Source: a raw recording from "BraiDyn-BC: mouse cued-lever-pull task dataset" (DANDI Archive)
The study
Wide-field calcium imaging of the dorsal cortex is combined with behavioural measurements in 25 mice trained over 15 sessions to pull a lever for water after a tone. The same mice were also imaged at rest and during sensory stimulation under anaesthesia.

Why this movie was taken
It is one of many recordings, not chosen for its content, and is a resting-state session before the first training day. Head-fixed awake male VG1-GC#85 (VGluT1-Cre::Ai162, 91 days old) has GCaMP6s in excitatory neurons, imaged through the intact skull; the signal is population activity, not single cells. Olfactory bulbs at top, visual cortex at bottom, left hemisphere on the left. Left panel: blue-excited fluorescence, fixed contrast. Right panel: blue minus violet dF/F (reduces blood-flow signals; some remain on vessels), against each pixel's 25th percentile in the clip, -8.2% (black) to +35.4% (white). 199 frames, 0-59.4 s, about 0.3 s apart, each averaging 9 raw frames. No spatial scale; bleaching not corrected. No tones or rewards; no lever pull detected; lick contact at 41.4 s. Load-sensor body movement (1 = session average) is 8.3 at 30-32 s and 10.1 at 32-34 s, otherwise 0.2-1.9.

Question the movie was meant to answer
How does activity vary across the dorsal cortex at rest, and does it relate to body movement?

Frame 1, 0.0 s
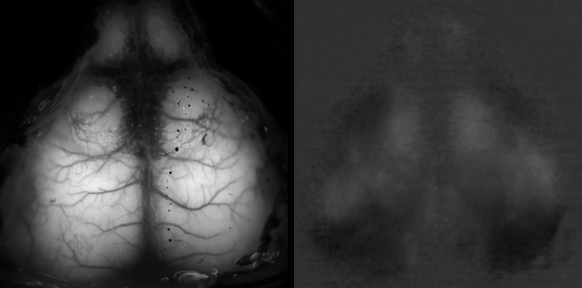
The dorsal cortex of an awake mouse lies under intact skull, with the olfactory bulbs in front, motor areas behind them, somatosensory areas to the sides and visual cortex at the back. Excitatory neurons carry GCaMP6s, which brightens when spiking lets calcium into the cell; each pixel pools many cell bodies and their neurites, so it reports local population activity, smoothed by the sensor's slow decay. Raw fluorescence mostly maps indicator expression, illumination and absorbing vessels, so the dF/F map is the better guide to activity. In other work, long-range and callosal connections, thalamic input and arousal-related neuromodulators coordinate such activity, often symmetrically across hemispheres, and movement can recruit much of the cortex. With no tone or reward, this recording asks how far spontaneous patterns follow the animal's own movement.

At the start the cortex is quiet but not uniform. Paired medial frontal patches, probably secondary motor cortex, and lateral, probably somatosensory, territories sit slightly above their own low reference, the right lateral one more clearly. Posterolateral cortex, including probable visual areas, is below its reference on both sides. This rough bilateral symmetry suggests shared drive, though residual blood-flow signal could contribute. One frame cannot show whether these patterns are rising or falling.

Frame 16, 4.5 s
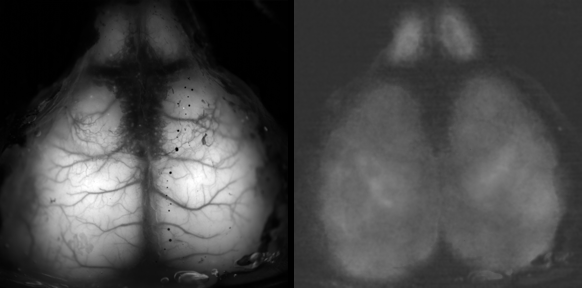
The cortex moves through a series of bilateral activity patterns and ends in a broad rise, so excitatory populations in both hemispheres are probably sharing drive. Anterolateral cortex falls below its reference at 0.6 s. By 1.5 s medial frontal, lateral (probably somatosensory) and midline posterior, probably retrosplenial, populations are raised, and the lateral patches outlast the midline signal. At 3.0-3.6 s activity occupies anterolateral bands, probably motor and orofacial sensory cortex, while posterior cortex is low. At 4.2 s frontal and lateral populations surge to about 11-18% while probable visual cortex is still near reference. By 4.5 s they have eased, parietal and visual cortex have filled in to a nearly even rise, and both olfactory bulbs have joined strongly.

This front-first spread within one or two samples suggests a shared state change, perhaps arousal, that reaches regions at different times; the bulb signal might accompany sniffing. Body movement averages 1.9 over 4-6 s, the first clear rise above the session average, so a small movement may accompany this activation, though a 2-s average cannot show which came first. The brighter parietal streaks may include residual vessel signal.

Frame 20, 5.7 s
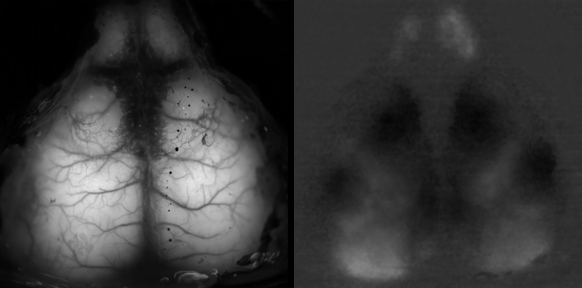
The broad activation breaks up from front to back. Medial frontal populations weaken by 4.8 s, while a diagonal, probably primary somatosensory, band and the posterior, probably visual, cortex strengthen to about 5.1 s. Lateral patches beside the band fall next. By 5.7 s these, the paired frontal areas and much of the posterior midline, probably retrosplenial, are below reference, leaving mainly posterior cortex raised, more on the left. The olfactory bulbs hold until 5.4 s and then drop, the left further, so they are not locked to frontal timing.

This staggered order argues against a uniform arousal signal alone; regional circuits probably shape how shared drive ends. Because GCaMP6s decays slowly, spiking probably dropped before the fluorescence did. The frontal lows may reflect withdrawn excitation or inhibition, though imperfectly corrected blood flow could deepen them. The band's broad, bilateral rise and fall makes the earlier vessel explanation less likely. Body movement averages 1.9 over 4-6 s, so limb and trunk feedback could contribute to the band.

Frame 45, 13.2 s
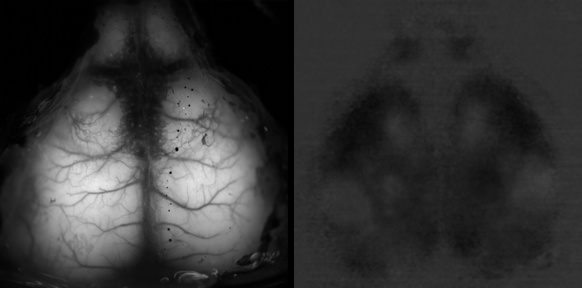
The cortex repeatedly switches between widespread excitation and quiet, without large body movement. Excitatory populations in both hemispheres are raised at 6.9 s, mostly low at 8.1 s, and strongly raised at 9.6 s in paired frontal, lateral (probably somatosensory or orofacial) and posterior areas, most on the right lateral side. By 10.8 s the midline, probably retrosplenial, populations have fallen while anterolateral bands persist. Most cortex is low by 12.0 s; frontal and lateral areas rise modestly for one sample at 12.6 s, and the low has returned by 12.9-13.2 s, apart from faint medial frontal and lateral patches.

Probable visual cortex again outlasts frontal areas, on the left at 8.1 s and the right at 12.0 s. This suggests that shared drive, perhaps neuromodulatory or thalamocortical, sets the swings while local circuits shape how they end.

The olfactory bulbs are low when cortex is high at 6.9 and 9.6 s, so their earlier joint rise was not a fixed part of the cortical state; they probably follow a partly separate drive, such as breathing or sniffing. Residual blood-flow signal could exaggerate the lows.

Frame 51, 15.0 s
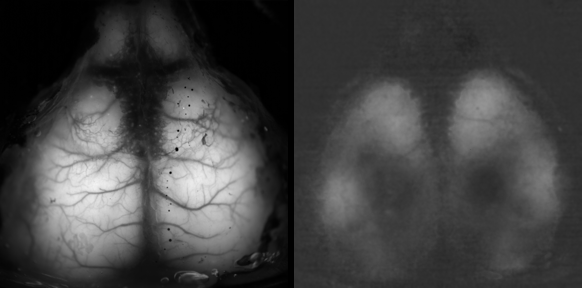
Frontal cortex leads a new bilateral activation, so regional circuits stagger the start of these episodes as well as their end. At 13.5 s only faint medial frontal and lateral patches stand out. By 13.8 s anterolateral populations, probably motor and orofacial areas, have risen steeply in both hemispheres, while the lateral patches dip and central parietal cortex, probably limb and trunk somatosensory, deepens, most on the right. Activity then fills medial frontal cortex at 14.1 s as the lateral, probably somatosensory, patches re-emerge and strengthen to 14.7 s. Posterior cortex recovers by 15.0 s, with central parietal cortex only near reference.

Reciprocal motor-somatosensory connections could recruit the lateral areas, though a shared thalamic drive reaching them later would look similar. The parietal low could be inhibition, withdrawn excitation or residual blood-flow signal. Body movement stays low, so an orofacial movement such as whisking is possible but unmeasured. The olfactory bulbs only return toward reference, again without joining the cortical rise.

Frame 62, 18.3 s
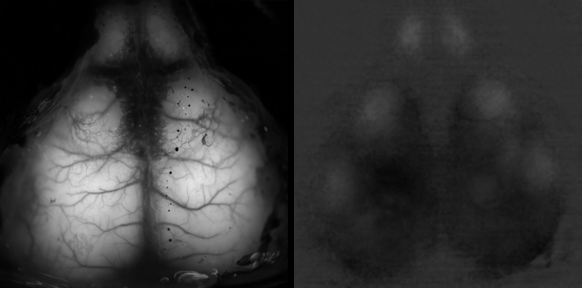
The cortical activation swells once more and then subsides into widespread low activity, but focal bilateral populations remain active, so the shared drive is probably withdrawn unevenly. By 15.6 s activity has concentrated in anterolateral cortex, probably motor and orofacial, as the lateral patches weaken. At 15.9 s the lateral areas reactivate with frontal cortex, and by 16.5 s activity has spread to retrosplenial and posterior areas on both sides, with central parietal cortex comparatively weak. Most areas then fade from 16.8 to 17.4 s, though a right posterolateral, probably visual, patch lasts to 17.1 s.

At 17.7 s paired lateral, probably somatosensory, populations briefly reactivate alongside frontal and posterior midline, probably retrosplenial, areas, while central parietal and posterior cortex sink. Such a synchronous, focal event suggests callosal coupling or common thalamic input. By 18.3 s the midline signal is gone and the lateral patches are faint, leaving small frontal islands. Frontal cortex thus outlasts visual cortex, so the earlier opposite order is not a fixed rule.

The olfactory bulbs rise only slightly, by 2-3%, from 17.1 s as cortex falls, which weakly supports partly separate drive. Body movement stays low; residual blood-flow signal may deepen the lows.

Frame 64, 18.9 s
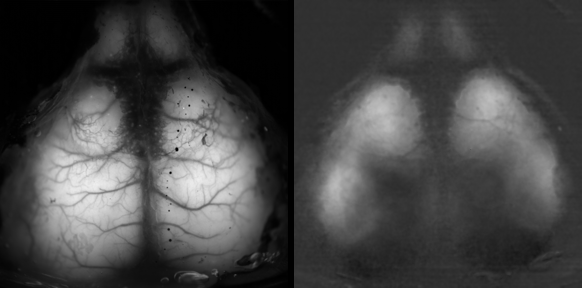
Frontal and lateral cortex ignite together in both hemispheres, ending the quiet spell. At 18.6 s only the anterolateral islands persist, the faint lateral patches have faded, and small paired foci, stronger on the right, appear just behind the islands, probably in forelimb or orofacial somatosensory cortex. By 18.9 s medial and lateral frontal populations and lateral, probably whisker-related, somatosensory populations are strongly raised. Central parietal cortex recovers only partly and posterior, probably visual, cortex stays low.

So large a rise within one or two samples suggests synchronous firing, probably through common thalamic input or motor-somatosensory and callosal connections. The foci could be an early seed, but the left one ends up in the dimmer bridge between frontal and lateral peaks, which argues against simple outward spread. Unlike at 13.8 s, the lateral areas do not visibly lag frontal cortex, so frontal lead is not obligatory.

The olfactory bulbs, already slightly raised, rise a little further as cortex ignites. Body movement averages 1.4 over 18-20 s, so a small movement or unmeasured whisking could contribute.

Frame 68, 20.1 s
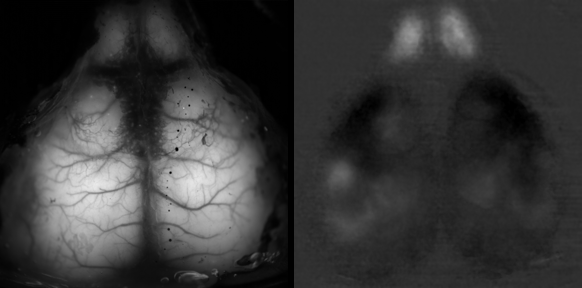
The burst passes from frontal to parietal and posterior cortex before collapsing, so the regions that fired first are also the first to fall silent. By 19.2 s frontal populations have roughly halved while central parietal and posterior, probably visual and retrosplenial, areas rise. At 19.5 s activity is moderate across most cortex. Anterolateral cortex then drops below reference by 19.8 s and deepens on both sides by 20.1 s.

The lateral, probably whisker-related, patches hollow out from 19.5 s, leaving a rim around a dimmer core, most clearly on the left. Early-active cells may be adapting or inhibited while neighbours stay active, though activity spreading outward could look the same. By 20.1 s a left lateral focus, a faint arc behind it and weak central parietal patches remain.

The olfactory bulbs climb to 19.5 s and stay high as cortex falls, though they overlap its later phase, so the two are not strictly opposed. Body movement averages 1.4 over 18-20 s, slightly raised while parietal cortex and the bulbs are active, as it was around 4.5 s. The anterolateral low is at least as deep before blood-flow correction, so residual blood-flow signal does not explain it.

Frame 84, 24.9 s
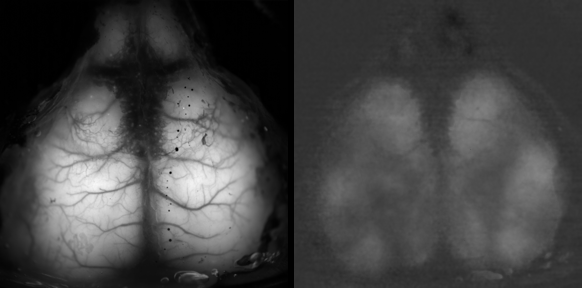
The cortex swings between opposed front and back states, falls into a very widespread low, then reactivates bilaterally. At 21.0 s frontal and anterolateral populations are far below reference while parietal and posterior, probably somatosensory and visual, areas are raised, with a sharp diagonal band on the left. The collapse noted at 20.1 s was therefore only a pause for posterior cortex. By 21.6 s this reverses weakly, with frontal areas near or slightly above reference and central and posterior midline areas low.

At 22.5 s nearly all lateral cortex is low. Averaged over the cortex this low is only about half as deep before blood-flow correction, so withdrawn excitation probably combines with a blood-volume change, whereas the frontal low near 21.3 s is fully present without correction. A broad rise at 23.1 s fades laterally by 24.0 s, leaving midline posterior, probably retrosplenial, populations raised. By 24.9 s frontal, lateral (most on the right) and posterolateral, probably visual, areas are active together, perhaps through common thalamic or neuromodulatory drive.

The olfactory bulbs peak near 21.0 s, then fade as cortex quiets and stay low as it recovers, again suggesting separate drive. Body movement is at or below its session average throughout.

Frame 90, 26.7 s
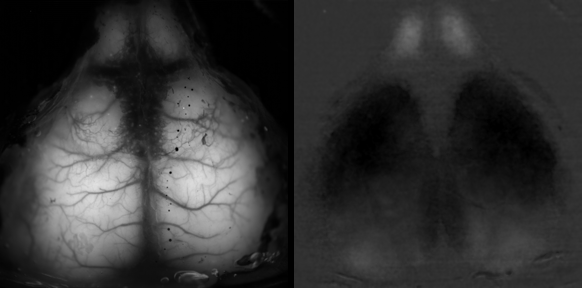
Activation evens out across the cortex, then collapses from front to back, a sequence much like that at 19.2-21.0 s. By 25.2 s the lateral, probably somatosensory, peaks have faded while probable visual areas strengthen. By 25.5 s central parietal populations have filled in, leaving both hemispheres almost evenly raised. Frontal cortex falls to near reference by 25.8 s and below it by 26.1 s, as the posterior midline, probably retrosplenial, also drops. Visual cortex stays raised on both sides to 26.4 s, then fades as the anterolateral low nears the display floor at 26.7 s. This low is equally deep before blood-flow correction, so withdrawn excitation or inhibition explains it better than blood flow.

The olfactory bulbs rise abruptly at 25.8 s as frontal cortex falls, and stay high. Their repeated pairing with frontal collapse suggests the bulb drive, perhaps sniffing or breathing, is less independent of cortex than I proposed, although the joint rise at 4.5 s shows the relation is not fixed. Body movement remains low.

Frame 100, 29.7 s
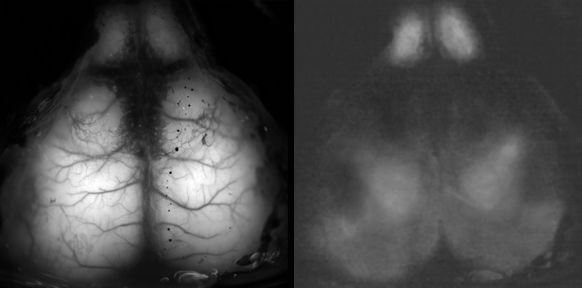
The cortex flips from posterior to frontal dominance and back, ending with probable limb and trunk somatosensory populations strongly active. By 27.3 s the deep anterolateral low has largely lifted while probable visual cortex sinks. Anterolateral bands are raised by 28.2 s, with a bright right focus, probably forelimb or orofacial somatosensory cortex. Rounded parietal patches appear faintly on both sides at 28.5 s, and the frontal bands fade by 29.1 s. By 29.7 s central parietal and visual areas are raised on both sides, frontal cortex is near or below reference, and a left lateral, probably whisker-related, pocket stays low.

The right focus lasts through the fade and forms the front tip of the parietal activation, so it may link the two phases, though both could share thalamic input.

The olfactory bulbs dim during the frontal rise and are strongest at 29.7 s, again rising as frontal cortex falls. Body movement averages 1.8 over 28-30 s, already above the session average, so early limb feedback, preparation or arousal could drive the parietal activation. The parietal activity at 4.5 and 19.5 s also came with slightly raised movement, while that at 21.0 s came with only average movement.

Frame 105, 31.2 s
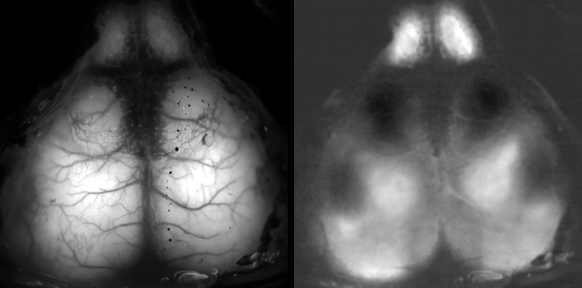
Body movement now coincides with strong activation of probable limb and trunk somatosensory cortex and visual cortex, the largest movement so far. Both sets of populations strengthen by 30.0 s, dip slightly at 30.3 s, then climb to roughly 22-29% on both sides by 31.2 s, while posterior midline areas rise about half as much. These rises are also strong before blood-flow correction, so they are mainly calcium. Limb and trunk feedback could drive the parietal part, and movement-related arousal could raise visual cortex. The rise had begun by 29.7 s, but the 2-s movement average cannot show which came first.

The activation is selective: paired frontal, probably motor, populations do not join, and lateral, probably whisker-related, pockets stay weak on both sides. Frontal cortex dips at 30.3 s, but its uncorrected fluorescence is back at or above reference from 30.6 s. The low that persists in the corrected map therefore depends on subtracting a rising violet signal, so a local blood-volume change or overcorrection could produce it as well as withdrawn excitation. Vessel outlines sharpen without any sideways shift of the tissue, which fits blood volume better than motion.

The olfactory bulbs reach their brightest so far, perhaps through sniffing or faster breathing.

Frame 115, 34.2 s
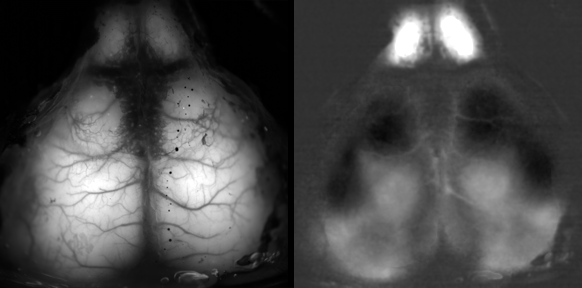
Limb and trunk somatosensory populations stay strongly active through the movement bout and fade as it ends, which fits sustained sensory feedback or movement-related arousal. The probable limb and trunk patches climb to 32-35% by 31.8 s and hold on both sides to 33.6 s; the right one reaches the display ceiling, so its true peak is hidden. The forward tip of the right patch, probably forelimb cortex, fades earlier, perhaps because limb use changed. Visual cortex peaks around 31.8-32.1 s, then weakens on the left while the right holds to 33.6 s.

Between 33.6 and 34.2 s the parietal patches drop sharply and lateral, probably whisker-related, cortex joins the frontal low. Uncorrected fluorescence stays above reference in both areas, while the implied violet signal there rises by about 8-12%, so reduced blood volume or overcorrection, as well as withdrawn excitation, could produce these lows. Load-sensor movement falls after 34 s, but its 2-s averages cannot order the two.

The midline sinus and a right draining vein flare by 31.8 s and largely fade by 33.3 s, probably blood-volume residue. The parietal patches outlast this flare, so it cannot fully explain them. The olfactory bulbs reach the display ceiling and remain bright after parietal cortex drops, perhaps through continued sniffing.

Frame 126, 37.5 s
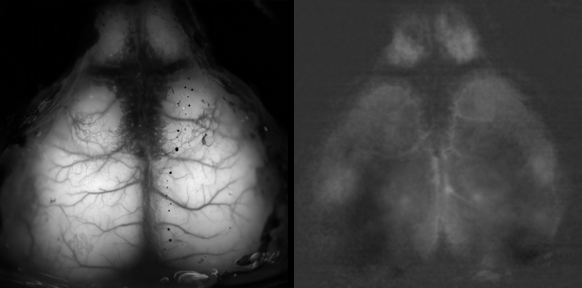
Limb and trunk somatosensory populations reactivate twice after the main movement, so the fade at 34.2 s was only a pause. The frontal low lifts on both sides by 34.8 s, when the parietal patches also rebound to about 20%. They dip by 35.7 s, after anterolateral cortex has become modestly raised at 35.4 s, and peak again at 36.3 s. The load sensor has fallen but still averages 1.8 and 1.7 over 34-38 s, above the session average, so continued small movements and limb feedback could sustain these peaks, as could lingering arousal or recurrent thalamocortical activity.

A left lateral, probably whisker-related, focus brightens at 36.0-36.3 s without a matching right one, which suggests local or one-sided sensory drive. Frontal and anterolateral cortex collapses by 36.9 s, again while parietal populations stay raised. By 37.5 s frontal cortex has rebounded, faint lateral patches appear on both sides, and parietal and visual areas have quieted.

The olfactory bulbs stay near the display ceiling to 35.1 s and then decline, even during the frontal collapse, so that pairing is not obligatory; their slow fade fits waning sniffing or breathing drive.

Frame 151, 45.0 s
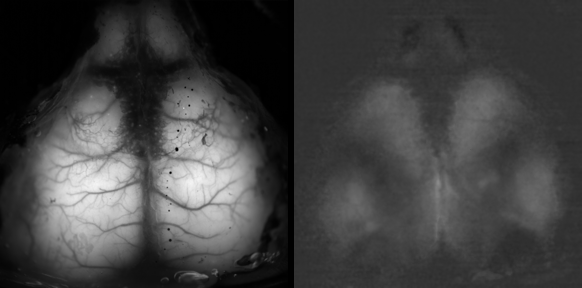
The cortex passes through several bilateral states with little body movement, so excitatory populations regroup without needing a movement bout. Frontal, anterolateral and right lateral areas are raised at 38.7 s, and most cortex is near reference by 39.9 s. Frontal and lateral, probably motor and orofacial or whisker somatosensory, populations rise from 40.5 s and peak at 41.1 s, just before the mouse contacts the spout at 41.4 s. Preparing to lick could contribute, but similar patterns occurred without lick contact. Retrosplenial populations surge to about 20% next, at 41.7 s.

By 42.6 s activity has split into paired anterolateral bands and posterior, probably visual and retrosplenial, cortex, with limb and trunk areas low between them. Front and back are thus not always opposed. Visual cortex has faded by 43.8 s. At 44.1 s frontal and lateral populations burst together to about 15-25% while limb and trunk areas stay near reference, then halve within one sample. At 45.0 s medial frontal and lateral patches remain active, resembling 1.5 s, perhaps a recurring callosal or thalamocortical network.

The olfactory bulbs decline from about 10% at 39.9 s to reference by 45.0 s, suggesting their drive has waned. The thin midline streak persists across these states, so it is probably residual vessel signal.

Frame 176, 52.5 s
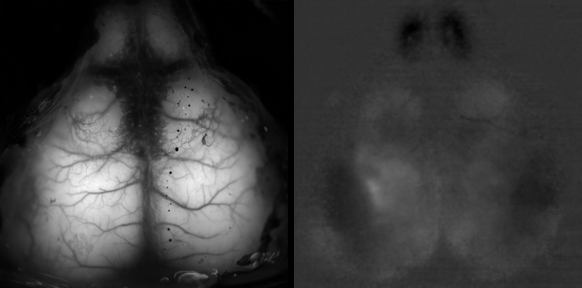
The cortex repeats its front-to-back activation sequence without large body movement, so this progression is probably a recurring internal pattern. Frontal populations strengthen in pulses to 46.5 s, with a right anterior-lateral peak at 46.2 s, probably orofacial or whisker somatosensory. By 47.4 s activity has evened out and reached visual cortex. By 48.6 s anterolateral cortex has collapsed while limb and trunk patches and right posterolateral cortex stay raised, as at 19.2-21.0 and 25.2-26.7 s. Most cortex is low by 49.2 s. A second broad activation at 50.1 s splits differently, into anterolateral bands and visual and retrosplenial areas by 51.3 s, so the ending varies.

By 52.5 s most cortex is near reference, with lateral lows on both sides. A left parietal focus stays raised alone through the 49.2 s low, is sharp at 50.1 s, fades at 51.9 s and returns by 52.5 s with no right match, suggesting local circuits or one-sided limb or trunk input.

The olfactory bulbs are already bright at 47.4 s, during the broad rise, fall below reference at 49.2-49.8 s, recover by 50.4 s, and are below reference again by 52.5 s. They thus follow posterior cortex loosely through both activations; sniffing may vary separately. Body movement only reaches its session average, over 46-48 s.

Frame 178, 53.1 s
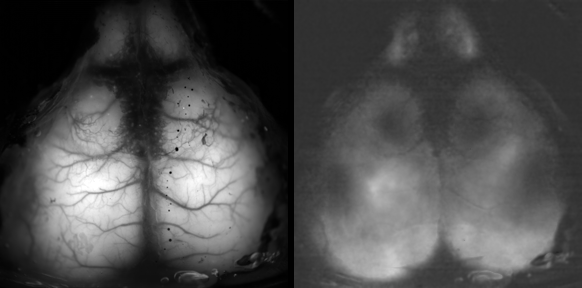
The cortex leaves its quiet spell through a broad bilateral activation that is strongest at the back. At 52.8 s frontal, parietal, visual and probable retrosplenial populations rise together, with medial frontal cortex weakest, so frontal cortex does not visibly lead as it did at 13.8 s. By 53.1 s frontal activity has already eased, while probable visual cortex strengthens on both sides, with a left posterior peak. Such a fast, shared onset suggests common thalamic or arousal-related drive, with regional circuits setting how long each area stays active.

The left parietal focus broadens into its surroundings, probably limb and trunk somatosensory cortex, and a right diagonal band joins it. The earlier one-sided activity may therefore have been a seed, though the right band is not its mirror image. Lateral, probably whisker-related, pockets stay relatively weak.

The olfactory bulbs remain below reference at 52.8 s, then jump well above it at 53.1 s. This lag fits partly separate drive, perhaps a sniff. Body movement averages 1.3 over 52-54 s, so this parietal, posterior and bulb activation again comes with slightly raised movement, as at 4.5, 19.5 and 29.7 s.

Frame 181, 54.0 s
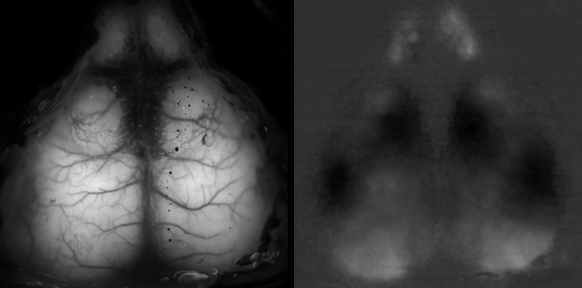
The activation collapses from front to back, repeating the sequence at 25.5-26.7 s, so regional circuits again end a shared burst at different times. Frontal populations drop to near reference by 53.4 s and below it by 53.7 s, while probable limb and trunk somatosensory patches and visual cortex fade more slowly. By 54.0 s the parietal patches are barely raised, and visual cortex remains the main active cortical area, securely on the right; on the left most of the remaining signal comes from the blood-flow correction.

Paired medial frontal and lateral, probably whisker-related, areas sink to deep lows. These are equally deep before correction, so withdrawn excitation or inhibition probably produces them. Small anterolateral frontal patches rise slightly by 54.0 s as medial frontal cortex deepens, so frontal cortex does not act as one unit.

A rounded right parietal patch stands out by 53.7 s opposite the left one, making the activation more bilateral than I described at 53.1 s. The olfactory bulbs brighten by 53.4 s and weaken by 54.0 s, before the frontal low lifts, so the two again do not track closely. Body movement averages 1.3 over 52-54 s.

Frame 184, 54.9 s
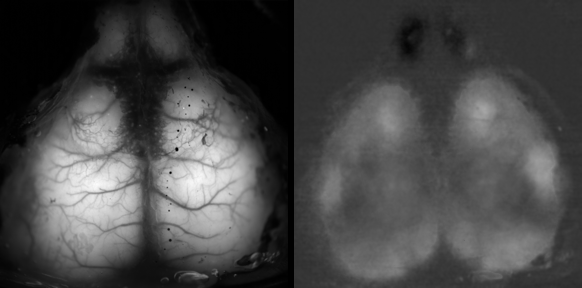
Frontal and lateral cortex fall to a deep low and then reignite together within about one sample, as if a shared down state ended in a synchronous burst. By 54.3 s the low forms a continuous anterolateral band on both sides while visual cortex stays raised. The small anterolateral patches I took at 54.0 s as frontal independence have sunk too, so they were probably just late to fall.

At 54.6 s small paired parietal foci and posterior midline, probably retrosplenial, populations strengthen slightly as the frontal low starts lifting. By 54.9 s nearly all cortex is raised, with peaks in frontal and lateral, probably whisker-related, areas (strongest on the right), the very regions that were lowest. The reversal, about 16-19% in frontal cortex, is just as large before blood-flow correction, so it is mainly neural. Recovery from inhibition or adaptation, triggered by common thalamic or long-range input, could explain it. Abnormally synchronous firing is also possible: some GCaMP6 mouse lines show brief, bilateral events above 10% centred on anterolateral cortex (PMC5604087), and only electrophysiology could tell.

The olfactory bulbs drop by 54.3 s, during the deepest frontal low, and stay low. Body movement remains low.

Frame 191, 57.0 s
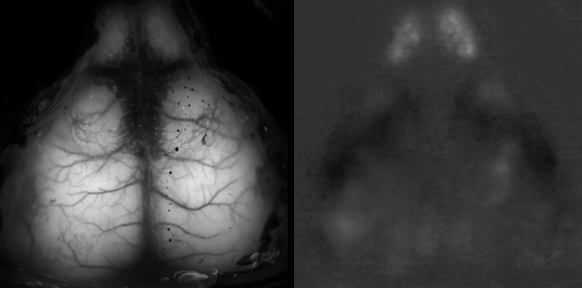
The cortex runs through two bursts in about two seconds, each ending in frontal and lateral areas before posterior ones. By 55.2 s frontal and lateral populations have dropped to near reference while visual cortex stays raised and paired parietal foci stand out. Lateral, probably whisker-related, cortex then sinks, most on the left, as anterolateral bands strengthen to 55.8 s. By 56.4 s nearly all cortex is raised. Frontal cortex is at or below reference at 56.7 s, leaving parietal and posterior areas active. By 57.0 s mainly a left posterolateral patch and a right diagonal band remain. This asymmetry suggests local circuits or one-sided input shape the ending.

The one-sample collapse at 55.2 s is as large before blood-flow correction as after it. Because GCaMP6s decays slowly, firing probably stopped abruptly, which makes the burst a brief, synchronous event.

The olfactory bulbs, low to 55.8 s, are high with cortex at 56.4 s and outlast the frontal collapse, as a sniff might do. Body movement averages 1.3 over 56-58 s, again slightly raised as parietal, posterior and bulb activity coincide.

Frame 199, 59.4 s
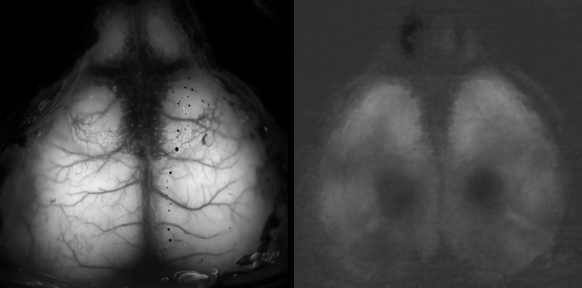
Frontal and lateral cortex fire again while paired parietal populations stay out of the burst, showing that widespread activation need not include limb and trunk areas. At 57.6 s lateral, probably whisker-related, patches and medial frontal cortex rise together on both sides, and by 57.9 s the lateral patches are fading as anterolateral areas strengthen. Most cortex sinks by 58.2 s. At 58.5 s anterolateral areas are low while medial frontal, midline and visual populations recover; frontal and lateral cortex then reactivate broadly by 59.4 s.

From 57.6 s paired parietal areas are dark against raised surroundings, the right one rounded and clearest; at 59.4 s both sit near reference inside active cortex. They lie in probable hindlimb or trunk somatosensory cortex, near the patches active during movement, and were also left out of the bursts at 15.0, 18.9 and 44.1 s. Weak body feedback or local inhibition could exclude them; their rounded, non-vascular shape makes vessel residue alone unlikely.

The olfactory bulbs stay high to 57.9 s, then remain low through the new rise. Body movement averages 1.3 over 56-58 s and 0.2 over 58-60 s. Across this recording, movement goes with parietal, posterior and bulb activity, while frontal and lateral bursts also occur without it.

